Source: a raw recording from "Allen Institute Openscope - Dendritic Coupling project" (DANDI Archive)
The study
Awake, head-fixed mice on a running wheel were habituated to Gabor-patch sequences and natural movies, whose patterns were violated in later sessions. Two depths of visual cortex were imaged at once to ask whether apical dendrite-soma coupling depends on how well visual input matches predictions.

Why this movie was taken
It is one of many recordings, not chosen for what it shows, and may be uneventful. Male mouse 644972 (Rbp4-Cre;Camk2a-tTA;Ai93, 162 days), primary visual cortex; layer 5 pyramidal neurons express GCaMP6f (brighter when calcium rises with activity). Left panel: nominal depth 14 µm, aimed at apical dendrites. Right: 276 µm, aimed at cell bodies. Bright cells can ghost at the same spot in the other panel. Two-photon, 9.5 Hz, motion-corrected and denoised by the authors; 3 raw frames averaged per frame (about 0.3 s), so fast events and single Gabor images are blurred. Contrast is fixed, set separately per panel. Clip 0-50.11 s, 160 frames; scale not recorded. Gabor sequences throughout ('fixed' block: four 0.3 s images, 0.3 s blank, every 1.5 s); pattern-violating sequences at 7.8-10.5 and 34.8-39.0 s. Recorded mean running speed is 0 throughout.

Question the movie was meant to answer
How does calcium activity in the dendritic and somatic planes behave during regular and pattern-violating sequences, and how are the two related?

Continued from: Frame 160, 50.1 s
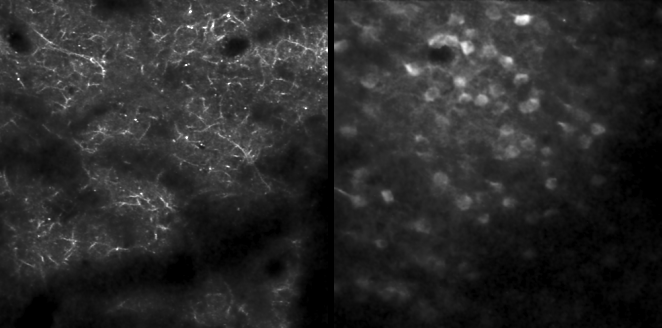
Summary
Layer 5 pyramidal neurons combine perisomatic input at the soma with apical tuft input; back-propagating spikes and local dendritic spikes can link or separate the two. GCaMP6f reported both compartments in a stationary mouse. Somata mostly signalled sparsely, passing activity from cell to cell, with rises within about a second and declines over roughly one to several seconds, probably bursts followed by calcium clearance. Many cells stayed steady, so resting brightness is a poor guide to activity. Small groups fired together at 6.6-7.6, 35.9, 42.9 and 47-49 s; the first was the largest and its activity carried on to about 10 s, while 13.6-16.7 s was quiet. Tuft transients were usually gone within about a second, with clear events around 6.9, 7.2, 8.2, 19.2, 23.3, 26.8, 30.6, 31.8, 33.1, 35.3, 37.2, 42.9, 47.6 and 48.8 s and weaker ones between. The strongest, at 23.3 and 42.9 s, came during regular sequences. By 50.1 s both planes were near baseline, except for a few somata still clearing calcium.

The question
The movie answers partly. Both depths show brief, selective transients, and some dendrites lit up more than once with the same soma: the forked end of the long dendrite with a lower-cluster soma (6.6-6.9, 47.3-47.6 s), branches beside it with the mid-group soma (7.2 s, one branch weakly at 37.2 s), and upper-margin segments with the far-end soma of the oblique row (23.3, 42.9 s). These pairings exceed what shifting the traces in time produces. The reverse often failed: the cluster soma fired at 19.9 and 32.5 s without its dendrite. Such one-sided coupling matches earlier V1 work, where nearly all tuft events had a somatic counterpart but about 40% of somatic events faded before the distal tuft (PMC6974354). Tuft events without a visible soma, as at 33.1 s, may simply have a parent out of view. Order was not fixed: same frame at 7.2 s, soma first at 30.3-30.6 s, tuft first by part of a frame at 26.5 and 42.5 s.

During violations (7.8-10.5, 34.8-39.0 s) tuft events occurred at 8.2, 35.3 and 37.2 s, a rate similar to that in regular sequences. Somatic activity was high in the first block but had risen before it, and was modest in the second. In another recording of this field, with blocks at almost the same times, the first block was among its quieter stretches. With two blocks and blurred single images, no violation effect on activity or coupling is established.

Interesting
1. The mid-group soma and the branches beside the long dendrite rose, held and dropped in the same frames at 7.2-7.9 s. In a recording of the same field eight days earlier, that soma was again the best match in the plane for those branches, in one joint event. I am fairly confident they belong together, less so that every branch does; at 37.2 s only one lit. A stack tracing the apical trunk, or stimulating that soma alone, would test it.

2. At one tuft junction different branches lit on different occasions (19.2, 23.3, 33.1, 35.3 s) while neighbours stayed dim. Since branch-specific events are rare and small in these neurons (PMC6974354), several neurons' dendrites probably meet there; branch-specific NMDA or calcium spikes are the alternative. Confidence is high for the selectivity, moderate for the explanation. Sparse labelling with fast imaging, and local NMDA receptor block, would separate them.

3. The long dendrite was brightest along its thick stretch at 42.9-43.2 s but at its forked end at 6.6-6.9 and 47.3-47.6 s, with different somata active each way. Two overlapping dendrites are more likely than one arbor recruited in parts. Confidence is good for the pattern and moderate for the cause. Volumetric imaging of sparsely labelled cells would decide.

